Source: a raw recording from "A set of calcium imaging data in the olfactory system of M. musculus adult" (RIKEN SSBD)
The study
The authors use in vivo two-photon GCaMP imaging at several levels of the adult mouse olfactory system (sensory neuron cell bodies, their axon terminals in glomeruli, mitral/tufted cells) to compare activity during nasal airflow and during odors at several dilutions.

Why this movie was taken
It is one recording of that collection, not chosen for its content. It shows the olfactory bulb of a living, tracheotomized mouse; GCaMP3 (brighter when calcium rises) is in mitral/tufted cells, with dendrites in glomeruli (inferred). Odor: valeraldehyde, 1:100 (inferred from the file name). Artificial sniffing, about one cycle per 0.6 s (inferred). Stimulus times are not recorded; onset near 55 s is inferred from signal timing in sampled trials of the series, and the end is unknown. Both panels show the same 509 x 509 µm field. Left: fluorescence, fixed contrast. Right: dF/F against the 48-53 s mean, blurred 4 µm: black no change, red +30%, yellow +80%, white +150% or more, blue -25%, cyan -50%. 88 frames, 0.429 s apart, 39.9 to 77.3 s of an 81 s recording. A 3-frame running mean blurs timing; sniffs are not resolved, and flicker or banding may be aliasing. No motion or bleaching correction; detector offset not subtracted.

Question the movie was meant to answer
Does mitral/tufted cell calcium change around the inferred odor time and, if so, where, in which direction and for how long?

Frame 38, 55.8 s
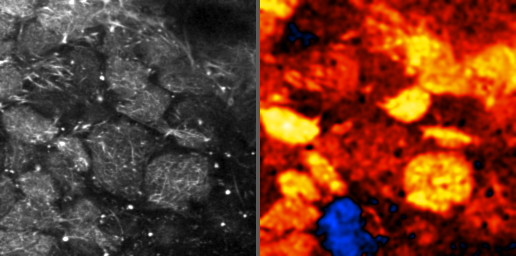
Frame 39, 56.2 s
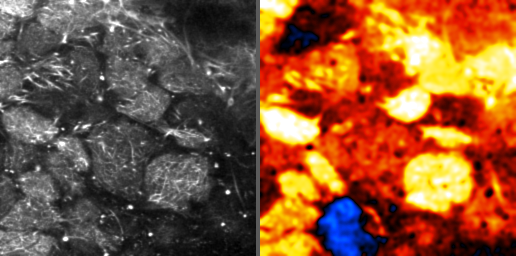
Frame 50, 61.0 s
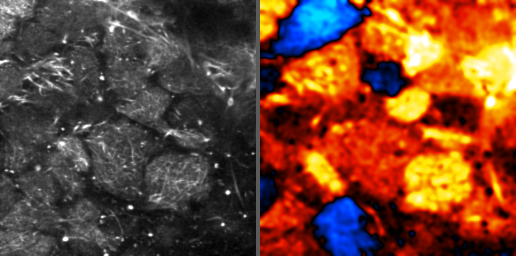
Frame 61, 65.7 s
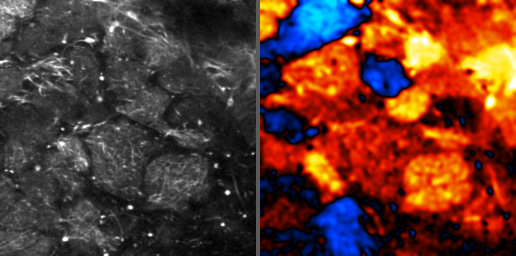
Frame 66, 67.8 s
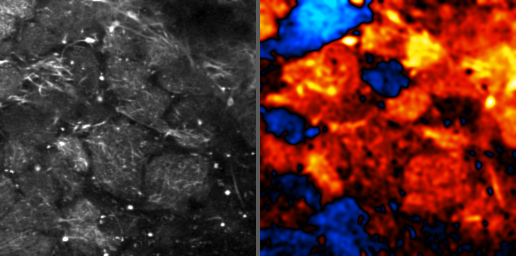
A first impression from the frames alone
A top-ranked responder switches off within about 2 s while the odor response continues elsewhere. Seen: the glomerulus is among the strongest at 56.7 and 58.0 s, still strong at 58.8 s, weak by 60.1 s, near baseline by 61.0 s and slightly negative from about 62 s. The lower-right glomerulus and the one below the upper-central glomerulus stay strongly excited. Inference: a delay followed by a rapid drop looks more like a threshold or switch (depolarization block of sensory neurons, or delayed inhibition) than gradual adaptation. High odor concentration could favor depolarization block, so this may be a feature of the highest-affinity glomeruli.

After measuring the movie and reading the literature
One smell-map unit quits early while odor continues
In one living mouse given a strong odor for about 12 seconds, one of six strongly excited regions measured in its smell map lost most or all of its response by about 6 seconds while the other five kept at least half, in three of three trials; the cause was not tested, and similar fast adaptation at high odor dose is already known.

The tests that would decide the mechanism, terminal imaging of the same glomerulus and lower dilutions, could not be run (a check refused a further trial). What follows is an observation; its cause is untested.

A glomerulus gathers axons of sensory neurons sharing one receptor, read out by mitral/tufted dendrites. Dendritic calcium was imaged during valeraldehyde 1:100. No stimulus log exists; a sharp common rise near 55.7 s and fall near 67.8 s suggest a pulse of about 12 s (inference).

Of six strongly excited regions, one, the left glomerulus, collapses early, in 3 of 3 trials of one field in one animal. At 61.0 s it keeps -5%, 6% and 23% of its peak; the other five keep 53-86%. In the main movie it peaks at +2.4, reaches half at 59.2 s and baseline near 61.4 s. Its pixels fall together, drift is under half a pixel, and background subtraction leaves the result. The 3-frame mean, about 1.3 s wide, blurs the shape but cannot create a 6 s difference between regions of the same frames.

The first reader's wording needs narrowing. The 80-20% fall takes 2.6 s; decline starts just after the peak; the undershoot appears clearly in one trial, weakly in another and not in the third. Two weaker regions also decay early, and a bottom-edge patch does so in two trials.

A switch is not established. The fall is more sigmoid than exponential in 3 of 3 trials, but a suppressed unit is equally sigmoid, and simulated gradual adaptation under the same averaging comes close.

The collapse comes later from trial 7 to 9 (58.1, 59.2, 59.9 s) as the lower-right response becomes slower and smaller. This suits dose-dependent adaptation, but three ordered trials confound dose with drift, the collapsed glomerulus's own peak does not follow the order, and two weak regions shift too.

Prior work favours falling sensory drive: input and dendritic calcium adapt together, more at high concentration, and habituation was placed in the periphery. Inhibition remains a serious rival. Depolarization block is possible but unshown: there is no clear rebound at odor end, the region with the largest peak stays active, and published silencing is mainly in neurons lacking olfactory marker protein. Receptor affinity was not measured.

I judge this a repeatable, unusually complete case of known fast adaptation. Compared with the nearest paper opened, PMC8059884, only the example and its timing shift are new. The source paper could not be read.

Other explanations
1. Delayed inhibition within the bulb, pre- or postsynaptic (about 30%). For: the upper-left unit falls in the same seconds with a similar sigmoid shape, upper centre also declines, LEFT goes below baseline in trials 7 and 8, and inhibition rising with total drive is proposed to affect sensitive glomeruli most. Against, weakly: upper-left and upper-centre times hold within about 0.2 s across trials while LEFT moves 1.8 s, which argues against one shared event, not against inhibition private to LEFT; dual imaging found little mitral/tufted suppression without reduced glutamate.
2. Gradual adaptation with no switch: compatible, and a form of the best explanation. Simulated exponential adaptation blurred by indicator decay and the running mean looks partly sigmoid.
3. Depolarization block of mitral/tufted cells themselves (about 5%). Against: calcium would be expected to stay up (inference, untested).
4. Motion, focus, bleaching, saturation or display (under 3%): checks against.
5. Odor ending early (under 2%): other regions fall only at 67.7-68.0 s.

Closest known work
Nearest opened: PMC8059884 (passages), glutamate input and calcium of mouse mitral/tufted glomeruli. Same: strong responders become strongly adapting at higher concentration; excited-then-suppressed responses exist (biphasic 3.5% of pairs). Differs: 3-4 s odor, different odors. Left as new: only one example of near-complete collapse during a longer (about 12 s) odor, and its trial-to-trial shift in time.
PMC11908152 (opened, passages): glomeruli with smaller responses at high concentration, explained by inhibition; says this is not rapid adaptation.
PMC4585128 (opened, passages): habituation after 30 s odor, attributed to the periphery; cites Lecoq 2009 for peripherally mediated fast adaptation during high-concentration odor in rats.
PMC6666444, Lecoq 2009 (tried, not in the open collection): probably the closest, known here only through citations.
PMC7198493 (opened, passages): depolarization-induced silencing mainly in receptor neurons lacking olfactory marker protein; OMP was found necessary to keep firing under cAMP overload.
PMC5517565, PMC5890244, PMC7335155 (opened, passages): no such early collapse in the passages read.

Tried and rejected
Switch-like shape: LEFT fits a sigmoid better than an exponential in 3/3 trials (AIC difference 84, 62, 72). This came out weaker on checking: the upper-left suppressed unit, left out of the first fit, is also sigmoid (101, 85, 58), and simulated gradual exponential adaptation with indicator decay and a 3-frame mean gives values up to 56 (medians 6-38), a check. LEFT exceeds all simulations tried, but not by enough to claim a switch. In the other 8 excited regions the largest value is 14.
Shared inhibitory event with the upper-left unit: disfavoured by timing only.
Off-rebound as a sign of release from block: LEFT reaches only +0.09, +0.06, +0.01 at 71-75 s after a minimum of -0.15, -0.08, -0.08; the unit below upper centre rebounds from 0.15-0.28 to 0.98-1.19 although it never collapsed.
Motion, focus, repeated frames, haze, saturation: checks. Other dilutions: not available.

